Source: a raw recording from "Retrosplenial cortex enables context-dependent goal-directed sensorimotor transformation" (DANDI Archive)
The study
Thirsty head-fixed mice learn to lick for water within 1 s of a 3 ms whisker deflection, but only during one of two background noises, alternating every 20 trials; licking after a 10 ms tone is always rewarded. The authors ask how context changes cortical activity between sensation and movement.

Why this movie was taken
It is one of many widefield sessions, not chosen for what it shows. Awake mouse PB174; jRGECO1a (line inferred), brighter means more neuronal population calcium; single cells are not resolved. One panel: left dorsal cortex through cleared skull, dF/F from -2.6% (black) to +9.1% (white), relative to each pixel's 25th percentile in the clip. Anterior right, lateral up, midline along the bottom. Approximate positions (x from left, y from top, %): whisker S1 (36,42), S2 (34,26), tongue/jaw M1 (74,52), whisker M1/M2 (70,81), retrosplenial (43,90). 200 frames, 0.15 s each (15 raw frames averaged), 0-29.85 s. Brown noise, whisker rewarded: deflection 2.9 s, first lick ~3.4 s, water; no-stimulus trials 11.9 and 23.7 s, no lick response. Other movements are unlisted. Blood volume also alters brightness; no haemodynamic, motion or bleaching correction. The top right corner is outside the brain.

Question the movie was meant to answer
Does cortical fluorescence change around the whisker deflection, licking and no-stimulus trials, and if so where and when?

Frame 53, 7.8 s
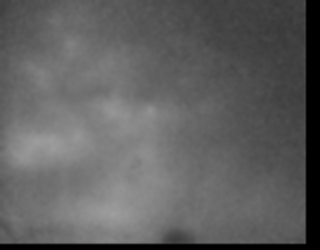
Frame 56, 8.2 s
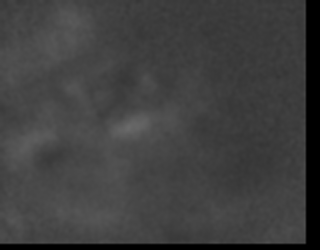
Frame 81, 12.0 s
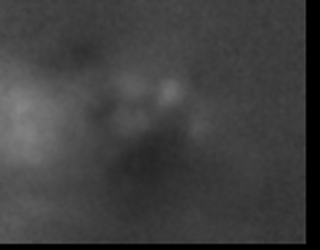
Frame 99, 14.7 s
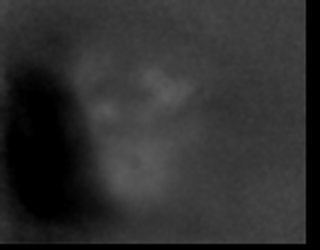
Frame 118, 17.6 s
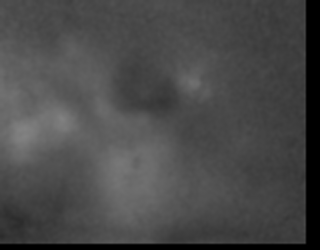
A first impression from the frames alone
Posterior silences tend to coincide with small active foci in face cortex. Frames: deep posterior troughs at 6.3, 9.3, 14.7, 15.3, 27.3 and 28.9 s each come with activity in face or mouth sensory cortex (about 2-4%), and the opening frame has a similar pairing with somatosensory patches. The notes stress opposition with trunk and limb cortex, but this face pairing seems to recur more often. Exceptions are 28.1 s, when the face patch is a trough, and 22.9 s, when it is nearly inactive. Inference: blinks, squints, chewing or whisking could activate face cortex while eye closure or a brain-state switch quietens visual cortex. The number of events is small and they were picked by eye.

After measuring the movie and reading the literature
Visual-cortex dips show no reliable face-cortex pairing
The back of the mouse's cortex dims sharply about seven times in this movie, and five of those dips contain a bright spot in face cortex, but shifting the timing gives nearly as many and none of four other calcium movies shows more face activity during dips.

The first reader saw small bright patches in cortex that receives touch from face and mouth whenever posterior cortex fell dark, and proposed blinks, chewing or whisking. That cause cannot be tested here: there is no face video, and only 30 s per session was opened.

The parts are real. Posterior cortex, probably visual, falls below -1.5% in seven events. At 14.7-15.6 s it alternates from frame to frame while the area outside the brain is steady. So fast and local a change would be unusual for blood (established knowledge), so I infer mainly neuronal dips, though no haemodynamic correction was made. Bright face patches are visible at 6.3, 15.3, 27.3 and 28.9 s.

The pairing is at best suggestive in this movie. Counted by event, 5 of 7 troughs contain a face patch above 2%, against 58% expected from time shifts; the mean event maximum lies at the 92nd percentile, other event measures at 87-92. Those results lean towards the first reader but none passes 95. Counted by frame the direction reverses: face maximum averaged 1.34% in trough frames and 1.56% in other quiet frames, and patches above 2% occurred in 23% and 29%. All 20 combinations of threshold and face box were lower at troughs, none significantly. At the deepest frame, one of seven events is above the 90th percentile. The named frames are an exceptional selection: none of 5,000 random sets of six trough frames matched them.

The test had power for a moderate effect: an added 0.75% in trough frames would be found in 92% of shifts, but 0.25% in only 19%. A small effect is therefore open.

It does not repeat. In 4 of 4 other calcium movies face cortex was lower at posterior lows (percentiles 0-3), and event maxima were below chance (percentiles 0-1). One windowed focal-contrast test of eight reached 99, unsupported by the face maximum in the same movie. The tdTomato control also fell together, so shared blood or motion signal may contribute and could mask an opposition.

I conclude that chance plus frame selection explains the reported tendency best. The claim covers five calcium clips, not the sessions. What remains is ordinary: repeated visual-cortex dips. The nearest opened papers describe 3-6 Hz widefield fluctuations in task mice (PMC7758730) and 5-Hz visual-retrosplenial episodes (PMC12894671). Linking the dips to these is inference, since 0.15 s averaging cannot resolve 5 Hz. The source paper, in passages read, reports neither dips nor pairing.

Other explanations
1. Facial movement or eye closure excites face cortex while visual cortex falls. For: 5 of 7 events hold a patch above 2%, percentile 87-92. Against: no frame-level increase, the event at 22.35-23.4 s has face box mean only -0.69 to 0.08%, and 0 of 4 other calcium movies agree. Cause untested. About 12%.
2. Trunk/limb opposition. Relative to a reference, trunk/limb is higher at troughs in the main movie (0.35 vs 0.05%, percentile 94) but not in the other calcium movies (29, 1, 3, 39). Not repeated.
3. A shared whole-cortex signal hides an opposition. After subtracting a reference, face is at percentile 12 in the main movie, 38, 87, 87, 74 in the others and 87 in tdTomato. Three or four lean upward, but so does the calcium-insensitive control; not shown.
4. Blood or motion as sole cause of the troughs: unlikely because of fast reversals in one area, but no correction was made.

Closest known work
PMC7758730 (opened, passages; nearest): widefield calcium in task mice; 3-6 Hz power is higher in visual and other cortex before misses. Same: low-frequency widefield fluctuations including visual cortex. Differs: power across trials, no trough-by-trough pairing with face cortex.
PMC12894671 (opened, passages): bouts of 5-Hz voltage oscillation in mouse V1 with co-occurring retrosplenial oscillation only. Same: rhythmic visual episodes; here some troughs also have a retrosplenial dip (-0.98% at 15.3 s, -1.19% at 27.3 s), others do not (+1.81% at 6.3 s, +1.37% at 22.95 s). Differs: voltage, visual stimuli, drug.
PMC8018737 (not opened, abstract): stimulus-induced 5-Hz V1 oscillations. PMC10466800 (not opened, abstract): review of blinks.
Left as new: nothing established; the face pairing was not found in print in these searches, but it does not pass its own test here.

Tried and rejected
Face mean, 95th percentile, smoothed maximum, focal contrast; five face boxes; fixed visual box and moving posterior minimum; four thresholds; lags ±5 frames; high-pass filters; global regression; reference subtraction; removal of lick epochs; circular-shift nulls by frame and by event; injected-signal power test. No face test in the main movie passed percentile 95; event-level ones came closest (92). Global regression gave negative anterior values, but regression itself forces some.
Display and processing: clipping at -2.6% hides true depth but not the face signal; 15-frame averaging limits timing to 0.15 s and may alias the alternation; subtracting each pixel's 25th percentile shifts offsets only; a 30 s excerpt gives few events. None would create a pairing by itself, but absent haemodynamic correction adds common signal that could mask an opposition. Area names rest on approximate atlas positions. A check output was cut, so the last two movies rest on checks.

